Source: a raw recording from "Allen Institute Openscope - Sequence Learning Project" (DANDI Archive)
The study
Head-fixed mice on a running wheel passively watch three 2 s natural movie clips (A, B, C) while two-photon microscopy images several visual cortical areas. Random-order sessions come before and after training on the fixed sequence A-B-C, to ask whether cortical neurons come to predict it.

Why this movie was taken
It is one of many recordings, an unselected excerpt 66 min into a random-order session with no earlier training on record; it may be uneventful. Awake female mouse 687158 (Cux2-CreERT2;Camk2a-tTA;Ai93), V1, 265 µm deep. GCaMP6f in upper-layer excitatory neurons brightens when a cell fires. Left: fluorescence. Right: same field as dF/F against each pixel's clip median, 0% black to +62% white. Flickering speckle is noise. 142 frames, 0-59.32 s, about 0.42 s apart, each averaging 4 raw frames, so fast events are blurred; single plane, motion-corrected, smoothed; 1.17 µm pixels. Onsets (s): B -1.2, C 0.8, grey 2.8, A 4.8, A 6.8, C 8.8, B 10.8, grey 12.8 and 14.8, C 16.9, B 18.9, grey 20.9-28.9, C 28.9, A 30.9, grey 32.9, A 34.9, B 36.9, A 38.9, A 40.9, C 42.9, A 44.9, grey 46.9, A 48.9, grey 50.9, C 52.9, grey 54.9, C 56.9, C 58.9. Running, 3 s means: 21-49 cm/s throughout.

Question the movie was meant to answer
Which cells, if any, change brightness, when, and does this relate to the clips, grey screen or running?

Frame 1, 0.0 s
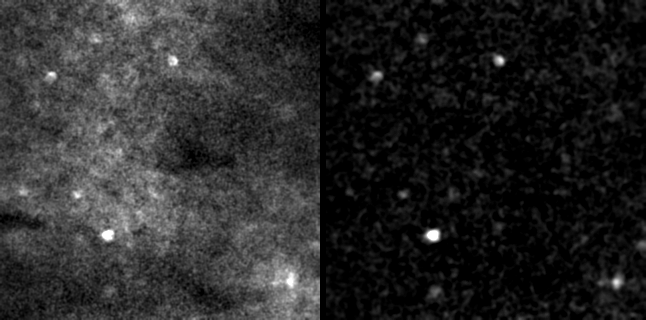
This is layer 2/3 of primary visual cortex, where excitatory pyramidal neurons receive visual input from layer 4 and the thalamus, plus feedback and locomotion-related signals. When one fires, calcium enters its soma and GCaMP6f brightens, then fades over roughly a second, so each soma reports recent spiking. In other work, such neurons fire sparsely, each preferring particular features within natural scenes, and running often raises their gain. The clips come here in random order with no earlier training on record, so this excerpt can probe responses to each clip, to grey or to running, but not a learned A-B-C expectation.

The network is now sparsely active, about 1.2 s into clip B in a running mouse. One soma is strongly above its own median, saturating the dF/F scale; three others are clearly raised, and a few more only faintly. Most of the tissue stays near baseline, its diffuse fluorescence probably coming from neuropil and quiet, dim somata, while the dark bands are probably blood vessels or their shadows. The active cells are scattered rather than clustered, as expected in mouse cortex, which lacks orientation columns. They may be responding to clip B, but one frame cannot separate that from running or spontaneous firing; later B presentations will test it.

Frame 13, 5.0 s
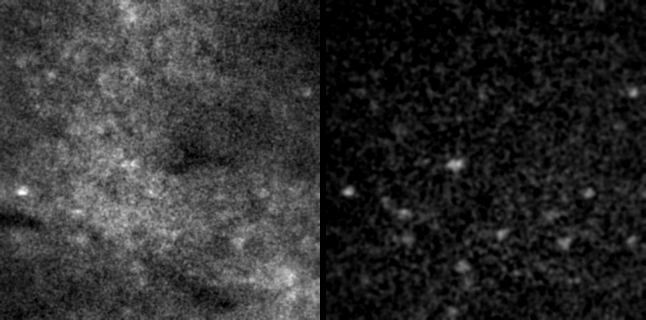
The active set turned over through clip C, almost emptied on grey, then widened as clip A began. The soma that dominated at 0.0 s faded over about 2 s, as GCaMP6f does once spiking slows. Of two upper-left neurons, one was already bright at 0.4 s, still in B, so C did not start its firing; the other jumped at 0.8 s, at the B-to-C switch, so either clip could have driven it. A top-edge neuron also lit faintly at the switch, then vanished. A central neuron fired strongly from about 0.5 s into C, and two lower ones late in C. This relay of brief transients suggests that cells respond to particular moments of a movie, though one presentation cannot prove it.

At 3.4 s, on grey, somata and diffuse signal were near baseline although the mouse kept running, so running alone does not sustain this activity. A left-edge neuron fired strongly from 3.8 s, before A, and a right-edge one more weakly; their signal now is not an A response. The new signal, about 0.2 s into A, is several modest somata plus a broad diffuse rise, probably neuropil calcium from a shared visual-onset drive.

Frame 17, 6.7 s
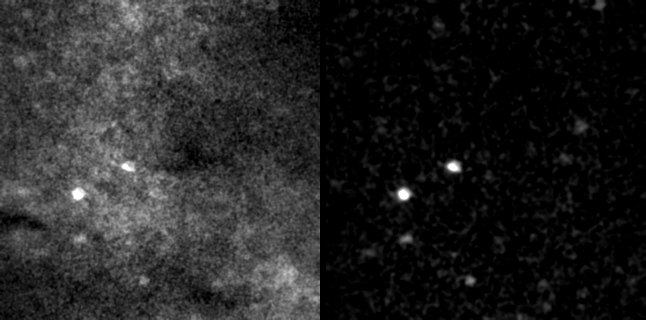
Clip A's broad onset activity has given way to sparse, strong firing. The diffuse rise and most of the modest somata weakened by 5.9 s and were near baseline by 6.7 s, so the shared drive was brief. The left-edge and right-edge neurons also decayed, consistent with the tail of spiking from before A.

A lower-right neuron then peaked about 1.1 s into A and was almost gone 0.8 s later, while two weak upper somata flickered on only at 5.9 s. A left neuron and a central one rose together by 6.3 s, about 1.5 s into A, and were brighter still at 6.7 s, so both probably kept spiking. The central signal sits where a weaker one appeared at onset: probably one cell driven twice, though an overlapping neighbour is possible.

This supports the relay idea: excitation and local inhibition probably leave only the best-matched cells firing. Clip A now repeats, so clip-locked cells should fire again near 7.9 and 8.3-8.7 s.

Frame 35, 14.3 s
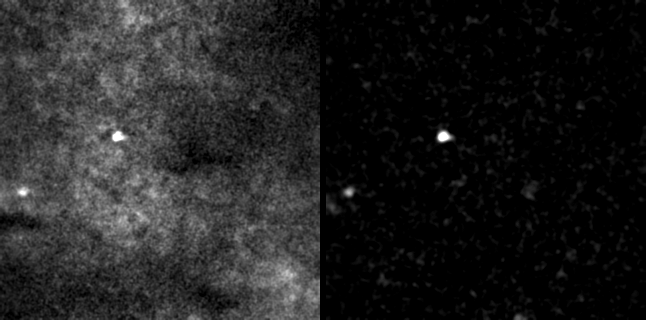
The network kept handing activity from one sparse set of neurons to another, and the repeat of A drew a largely different set. At 8.0 s, about 1.2 s into the second A, the lower-right neuron was not visibly active, and the left and central cells had faded to weak tails. Instead, a lower neuron that had fired late in C flared about 0.4 s into this A, so it is not C-specific. The soma that dominated at 0.0 s lit at 8.4 s and saturated at 8.8 s, across the A-to-C cut, so it does not need B. Adaptation or trial-to-trial variability could explain A's changed set.

Early in C, two upper neurons fired at 9.3-9.7 s. At 10.5 s, late in C, several cells rose, including two lower neurons. The lower one is the late-C cell seen earlier, but its upper companion is a different soma about 30 µm away. Clip B recruited only modest scattered somata, but the top-edge neuron lit again near B's end, at 12.6 s.

On grey, an upper-central neuron now fires strongly. It was also active from late C into B and back near baseline by 13.0 s, so this is new spiking. The left-edge neuron that fired on the previous grey is active again too. Such firing is probably internally driven, though a delayed visual effect remains possible.

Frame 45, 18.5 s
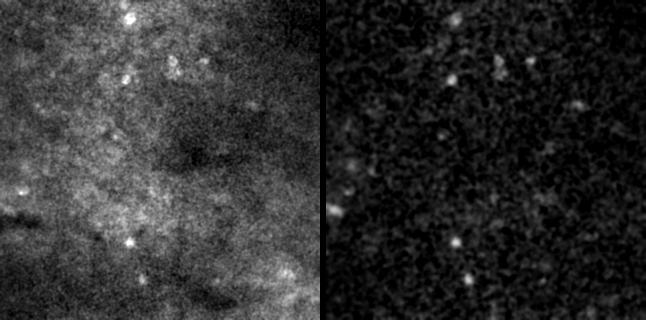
Internally driven firing on grey has given way to a clip-timed sequence. The upper-central neuron stayed saturated until 15.6 s, then faded to a faint trace by 17.2 s, so its spiking stopped before or around C's onset. A second left-edge neuron, below the one active at 14.3 s, ignited by 15.1 s, still on grey. It was silent on the earlier grey, so two neighbouring cells fire here independently. Its signal outlasts a single brief burst, so it probably kept spiking at a falling rate into C. The mouse slowed to about 21 cm/s around this time without silencing either cell.

Clip C first recruited weak somata, then two upper neurons strongly about 0.8 s in; one of them also fired 0.5-0.9 s into the previous C. By 18.5 s both had faded, and another set had risen: several upper somata and two lower neurons. The lowest of these has now fired late in all three C presentations, and its partner in the first and third, which suggests locking to features late in C. The lowest cell also fired early in an A, so it is not selective for C. The central neuron that fired strongly midway through the first C did not repeat, so reliability differs between cells.

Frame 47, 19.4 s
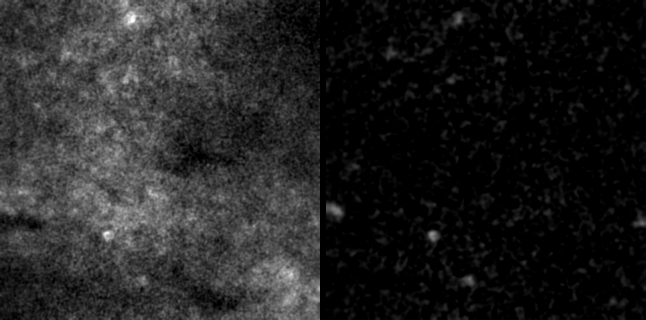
As clip C gives way to B, the late-C ensemble falls silent and the network becomes very sparse. The two lower neurons dropped out separately: the upper one was almost gone by 18.9 s, as expected after a brief burst, while its partner held on and is now only a weak tail. They therefore probably respond to slightly different late-C moments rather than to one shared drive. The topmost neuron brightened until about the switch, then faded, and the other upper somata have nearly returned to baseline.

About 0.5 s into B, a soma has lit up just left of the vanished lower neuron. It is the cell that dominated at 0.0 s, also in B, so it is a B candidate. However, it stayed quiet in the B at 10.8 s and saturated across the A-to-C cut at 8.8 s, so it is neither fully reliable nor B-specific. The next B, at 36.9 s, can test it. The left-edge neuron remains active, and a weak signal appears at the right edge.

Diffuse signal fell across the switch, with no broad rise like that at A's onset from grey. Probably movie-to-movie cuts recruit less shared onset drive, or B's opening frames drive this region weakly.

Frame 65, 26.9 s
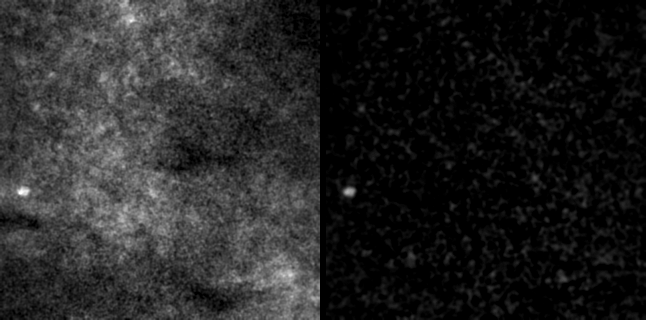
With B over, the network settles into sparse firing on grey, sustained mainly by one left-edge neuron. Late in B, the candidate B cell had brightened further, so it probably kept spiking through much of the clip. The top-edge neuron, silent at 19.4 s, saturated at 20.6 s. It was also lit, more weakly, near the end of both earlier B's, always 1.7-2.0 s after onset, so it is now the best clip-locked candidate. Both faded after B ended, consistent with clip drive.

Diffuse signal dropped as soon as grey began, probably as shared visual input fell. The upper-central neuron that fired on the previous grey nevertheless saturated again at 21.9 s and faded over the next seconds; both times its burst came about 1 s after B ended. A lower-left one fired at 24.4 s, then faded.

The left-edge neuron, above the one active at 19.4 s, was lit by 21.0 s, dimmed, strengthened at 24.0 s, dimmed, and is now brighter again. Passive calcium decay cannot rebrighten it, so it must be firing repeatedly. It has fired on each grey period so far, making it a candidate grey-preferring cell. Running continued throughout, so it may supply permissive drive; C's onset at 28.9 s will test whether clips suppress it.

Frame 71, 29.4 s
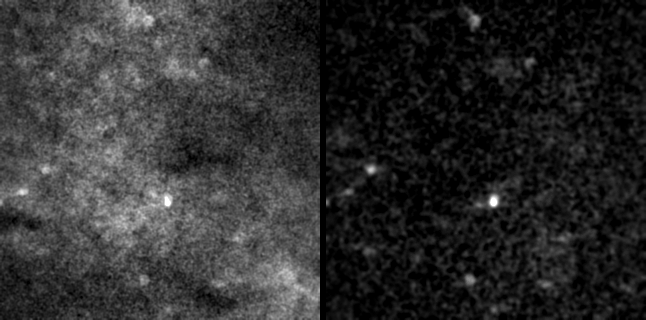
Clip C's arrival turns the network from spontaneous grey firing to a broader, visually driven state. The left-edge neuron had already faded to a faint trace by 28.2 s, still on grey, so its spiking had slowed before C and the planned test of clip suppression is void. Its site is weakly active again now, which argues against a strict preference for grey.

At 28.2 s, about 0.7 s before C, two upper neurons and a patch near them rose together. The two had largely faded by 28.6 s, while the patch persisted into C. With no screen change to trigger it, this was probably a brief internally driven event.

Diffuse signal then rose across the field at 29.0 s and persists, supporting shared neuropil drive when a clip replaces grey. About 0.5 s into C, a central neuron saturates abruptly, joined by left, top and lower neurons. The sudden rise implies a spike burst, probably driven by C's early frames. C at 42.9 s can test whether these cells repeat.

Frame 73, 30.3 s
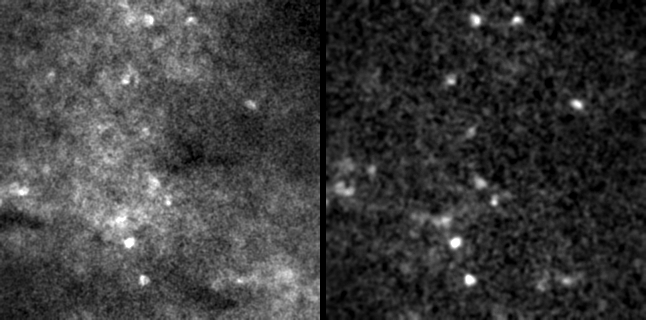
Clip C is now recruiting its mid-to-late ensemble as the early responders fall silent. The central neuron that saturated 0.5 s into C has faded to a weak tail over 0.9 s, and the left neuron has dimmed too, as expected after brief early bursts. One top neuron saturated about 1 s into C and is already declining, while its right-hand neighbour, an upper-right neuron and a small upper soma have risen since, so cells join at different moments.

Two lower neurons are now saturating, 1.4 s into C. The upper one was first visible at 29.9 s, whereas its partner had been weakly active since early C before strengthening sharply. The lower partner has now fired late in all four C presentations and the upper one in three, missing only the C at 8.8 s, where a neighbouring soma fired instead. This strengthens the case for clip locking, although the lower cell also fired early in the second A. Steady running alone would not explain such timing.

Diffuse signal has also risen again, to its highest so far, with patchy activity at the left edge and above the lower pair, probably from neuropil and weakly active somata sharing synaptic drive.

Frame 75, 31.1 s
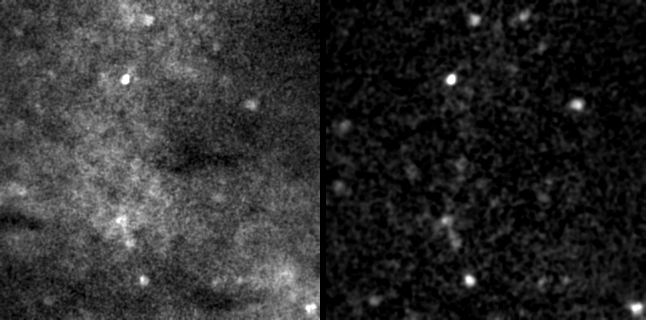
As clip C cuts to A, the late-C ensemble is switching off one cell at a time. In the lower pair, the upper neuron held until 30.7 s and is now weak, while its partner is still bright. That is the same order as at the end of the previous C, so the pair's relative timing also seems to repeat. The small upper soma jumped to saturation at 30.7 s and stays there, implying a late-C burst. The top neuron dimmed strongly at 30.7 s and then returned; other somata did not dim with it, so renewed spiking is likelier than a focus shift.

Diffuse signal has fallen and the left and central patches have faded, only 0.2 s into A. At the same delay after grey, A produced a broad rise, so this favours the idea that movie-to-movie cuts recruit less shared onset drive.

A neuron in the lower-right corner, silent at 30.7 s, is now bright. Its burst straddles the cut, so late C or early A could have driven it; A's onset at 34.9 s can test this.

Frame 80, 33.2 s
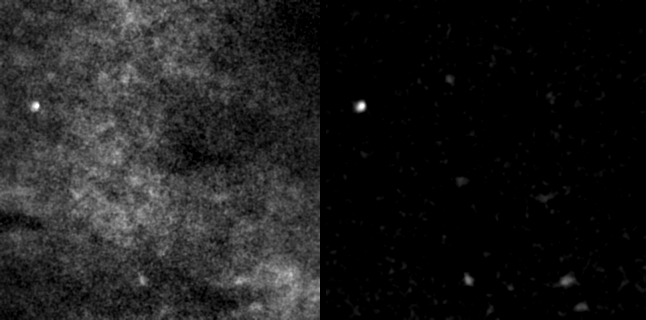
Clip A took over with its own sequence of bursts, and the network is now quietening about 0.3 s into grey. The late-C cells decayed first, and the corner neuron was nearly gone by 32.0 s, fitting one brief burst at the cut. About 1.1 s into A, an upper-left corner neuron flashed and a central neuron began to rise. By 32.4 s, 1.5 s into A, the central cell peaked as a left neuron and a lower-right one ignited abruptly. The left neuron brightened further by 32.8 s while the other two faded.

Left, central and lower-right neurons also fired in the first A, but these are different cells, lying about 115, 45 and 30 µm from the earlier ones. The first A's left cell was only weakly active this time, and its central cell was silent. Clip A has therefore recruited a new strong set rather than repeating one. The corner flash does match a weak flash at the same site 1.1 s into the first A, making that cell the better A candidate; A at 34.9 s and its repeat at 40.9 s can test it.

The left neuron's signal now is probably mostly fading calcium from A. Diffuse signal fell sharply, probably as shared visual drive ended, though lost screen light or a focus shift could contribute.

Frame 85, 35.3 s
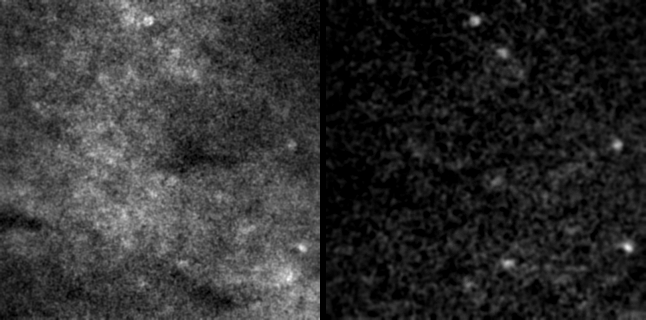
Grey lets the network quieten into a few spontaneous bursts, then clip A switches on shared activity again. The left neuron faded steadily from 33.2 s and was gone by 34.9 s, confirming that its signal on grey was mostly calcium clearing after A. A top-right neuron fired meanwhile, appearing at 33.7 s, peaking at 34.1 s and vanishing by 34.9 s, so this brief burst was probably internally driven.

Diffuse signal rose across the field around A's onset, as with the first A after grey. This strengthens the case that grey-to-clip transitions recruit shared neuropil drive, although the immediate, fairly even rise could include leaked screen light.

About 0.4 s into A, two upper neurons, a lower one and one near the lower-right edge have lit up, probably driven by A's opening frames. The last lies about 70 µm from the corner cell of the C-to-A cut, which is silent, so early A probably did not drive that cell. Instead, this edge neuron and the lower one both flashed weakly about 0.8 s into the second A, so they may favour early A. A right-edge neuron joined in the onset frame; it is a neighbour of one that fired weakly at 34.1 s, not the same cell.

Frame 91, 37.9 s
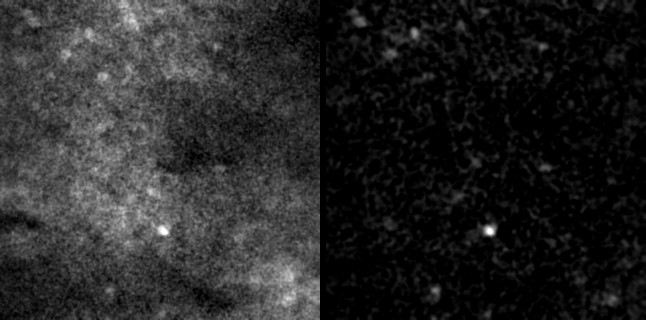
Clip A's brief bursts give way to a very sparse B response dominated by one neuron. A's opening responders in the lower field were fading by 35.8 s, and diffuse signal fell as the onset drive passed. Upper neurons then fired in turn, two peaking at 35.8 s and a neighbour at 36.2 s.

Neither the left, central and lower-right cells of the first A nor the different set of 32.4 s fired at 36.2-36.6 s, although this A followed grey. Adaptation from a preceding A therefore cannot explain every failure; variable responses or weak clip locking are likelier. The upper-left corner neuron did rise about 1.3 s into A. It has now fired at 1.1-1.3 s in three of four A's, weakly in the first, so it is a better A candidate. A lower-right neuron flashed only at the A-to-B cut.

About 0.5 s into B, a lower-central neuron lit up, and it now saturates. It is not the earlier B candidate, which lies about 65 µm away and stays silent, so that prediction has failed so far. This neuron was also silent in the previous two B's, so the strongest cell of B has changed. Diffuse signal again did not rise at the cut.

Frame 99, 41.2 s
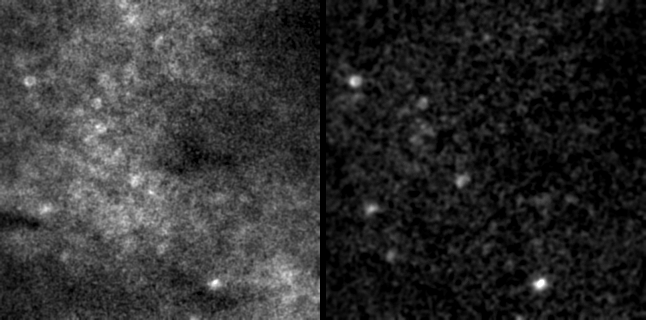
Late B hands over to two A's in a row, and early-A activity partly repeats. The lower-central neuron dimmed by 38.3 s and was nearly gone by 39.1 s, so its spiking stopped before B ended. The top-edge neuron was rising at 38.3 s and saturated at 38.7 s, just before the cut to A, so B, not A, drove or coincided with its onset. It has now lit late in all four B's, 1.7-2.0 s after onset, making it the clearest clip-locked candidate. A neighbour peaked just after the cut.

An upper-left neuron fired about 0.6 s into A, disappeared by 40.8 s, and is weakly active again 0.3 s into the repeat, making it an early-A candidate. A central neuron fired late in A, at the same site and delay as in the A at 30.9 s, making it a late-A candidate; it is not the first A's central cell. A lower-right neuron, the one that peaked 1.1 s into the first A, has been active since 39.5 s and is now brighter, implying continued spiking across the repeat.

Diffuse signal rose strongly at this A-to-A cut, about as much as after grey, but hardly at B-to-A. This weakens my rule that movie-to-movie cuts lack shared onset drive; the images do not shift sideways, but a slight focus shift could contribute.

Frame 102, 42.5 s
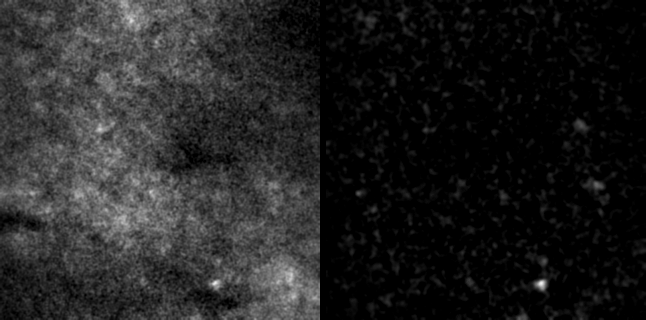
The second A has burned through its early responders, leaving one persistently active cell and quiet tissue about 1.6 s into the clip. The brightest upper-left neuron faded by 41.7 s, and the central one was nearly gone by 42.1 s. The weaker upper-left neuron, the early-A candidate, stayed lit until 41.7 s and then vanished, so its early firing repeated. A left neuron near the edge peaked at 41.7 s, another upper-left cell flashed only at 42.1 s, and two right-side neurons are now weakly active, so the relay continues. The lower cell that fired late in C also flashed about 0.8 s into A, as it did in the second A, which further weakens its C selectivity.

The late-A central neuron did not fire again in this repeat beyond its fading tail, and the first A's left and central cells stayed silent in both A's, so late-A responses remain unreliable. The lower-right neuron has been active for about 3 s and is only now dimming, implying sustained spiking across both A's rather than a response to one moment.

Diffuse signal fell as the onset rise passed, probably from waning shared drive, though a slight focus shift could contribute.

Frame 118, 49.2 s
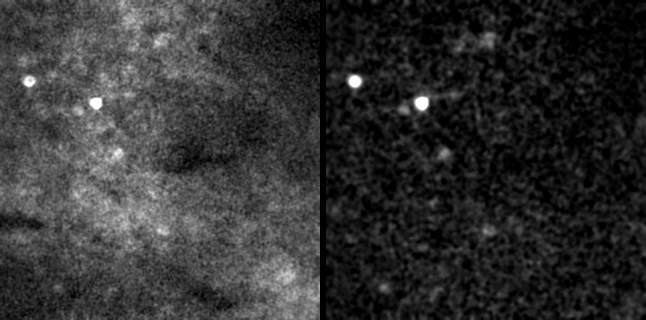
Clips C and A each recruited a brief sequence, grey quietened the network, and a new A has reopened it. By 0.4 s into C, the early-A candidate in the upper left and a central neuron had fired. The central cell is the one that fired 0.5-0.9 s into the first C, so it is C-linked but unreliable, having missed the two C's after that and been only weak in the fourth. At 1.7 s both members of the late-C pair rose at their usual delay but weakly, so timing repeated and gain did not.

Clip A then brought back the lower-right neuron that had fired through the previous A's, peaking about 1 s in, close to its delay in the first A. The first A's left neuron, weakly active since late C, strengthened sharply by 46.3 s and stayed saturated into grey before fading. This revives it as a late-A candidate without its central partner.

About 0.3 s into A, diffuse signal has risen, again supporting shared onset drive after grey. The early-A candidate and a neuron near the left edge now saturate. The left-edge cell was already lit at 48.8 s, around the end of grey, so A may not have started it. The early-A cell also fired in C, so it is not clip-specific.

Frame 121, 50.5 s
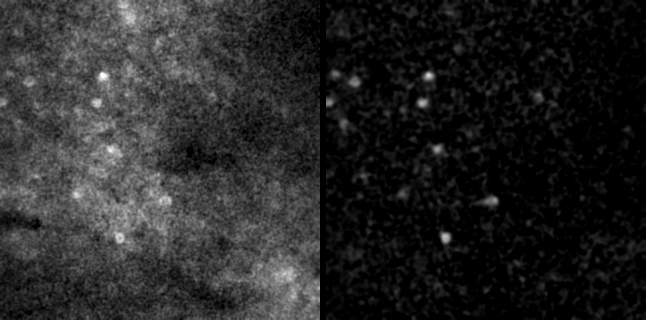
Clip A has moved from its opening drive to a relay of staggered bursts, now weakening about 1.6 s in. The two neurons that saturated at 49.2 s stayed bright at 49.6 s and are now weaker, as expected once spiking slows. One of them is the early-A candidate itself, which therefore fired again within about 0.3 s of A's onset. A top neuron flashed about 0.7 s into A and has almost vanished, while a cell just above the early-A candidate was only starting to rise. That cell saturated by 50.1 s and is already fading; it also fired 0.9 s into the A at 34.9 s, making it a second, slightly later A candidate.

About 1.2 s in, two lower neurons and several weak left-edge somata joined. A central soma has strengthened since, but it is not the earlier late-A central cell, which is silent. The first A's left neuron is only weakly active, and the lower-right neuron is silent, weakening its case as A-preferring.

Diffuse signal fell by 49.6 s and remains lower, again suggesting brief shared onset drive followed by sparse firing, probably shaped by local inhibition.

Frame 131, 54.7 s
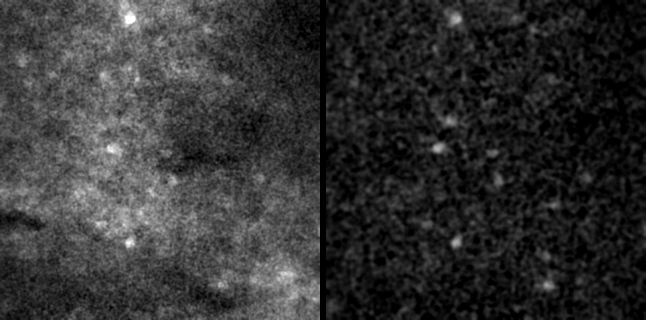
Late A firing shuts down on grey, leaving almost one active cell before C builds a new set. The A responders were faint traces at 51.3 s, while a top-right neuron fired strongly, peaked near 51.7 s and faded through C. The top-right neuron that fired on grey after A at 33.7 s is a different cell, about 70 µm away and silent now, so this burst is better read as spontaneous or as a one-off A-offset response. The left-edge neuron that saturated at 49.2 s fired anew by 52.6 s, before C, so C did not trigger it.

A central neuron, the one that strengthened late in the last A, was weakly active before C and has brightened through it. It is not the central cell that fired in two earlier C's, which stays silent, and its late-A activity argues against C specificity. Top and lower neurons have joined. The lower one is the upper member of the late-C pair, firing 1.4-1.8 s into C as before, while its partner is silent; this is its fifth response in six C's.

Diffuse signal is highest now, 1.8 s into C, rather than soon after onset. Late-C features may therefore recruit shared neuropil drive too, although a focus shift could contribute.

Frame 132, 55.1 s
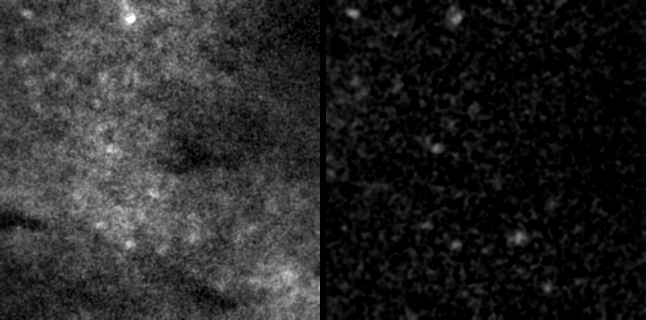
Clip C's shared drive is collapsing as grey begins, leaving a few active somata. Diffuse signal has fallen across the field only about 0.2 s after the switch. The central neuron has dimmed, its upper neighbour is almost gone, two weaker cells to its right have faded to faint traces or vanished, and the lower and lower-right neurons are weaker. Less spiking with calcium clearance probably explains much of this. However, so even a drop, with some somata lost within one frame, could also include a focus shift or lost screen light. The top neuron is only slightly dimmer, so it probably spiked until near the switch.

Two neurons brightened against this fall, in the upper-left corner and the lower-central field. Their bursts straddle the switch, so late C, C's offset or spontaneous firing could have driven them. If the corner neuron is the one that flashed about 1.1-1.3 s into two earlier A's, it is not A-specific.

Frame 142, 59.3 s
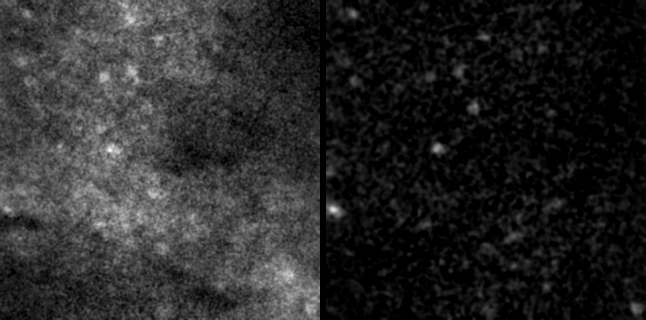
Grey again allowed strong firing in a few cells, then C added its own responses, now waning 0.4 s into a repeat of C. The upper-left neuron that had also fired on the previous two greys saturated by 56.0 s, about 1.1 s into grey, with a lower-right one, so C triggered neither. The first stayed saturated into C, implying continued spiking, then faded. The left-edge neuron that ignited before the C at 16.9 s also began rising before this C, by 56.4 s, and strengthened by 57.2 s, so C may only have boosted it.

The central neuron active late in the last A and through the previous C, weak on grey, rose by 57.2 s and was brightest near 58.1 s, 1.2 s into C. It is a C-linked candidate, though its late-A activity argues against specificity. The central cell of the first and fifth C's flickered only weakly, 0.3 s in. Neither member of the late-C pair fired at 58.5 s, the first C that the upper one has missed since 8.8 s. Diffuse signal barely rose at onset but more than doubled late in C.

Overall, clips bias which cells fire and when, most clearly for the top-edge cell late in B, but responses vary and strong bursts also occur on grey. Running never stopped, so its contribution remains untested.

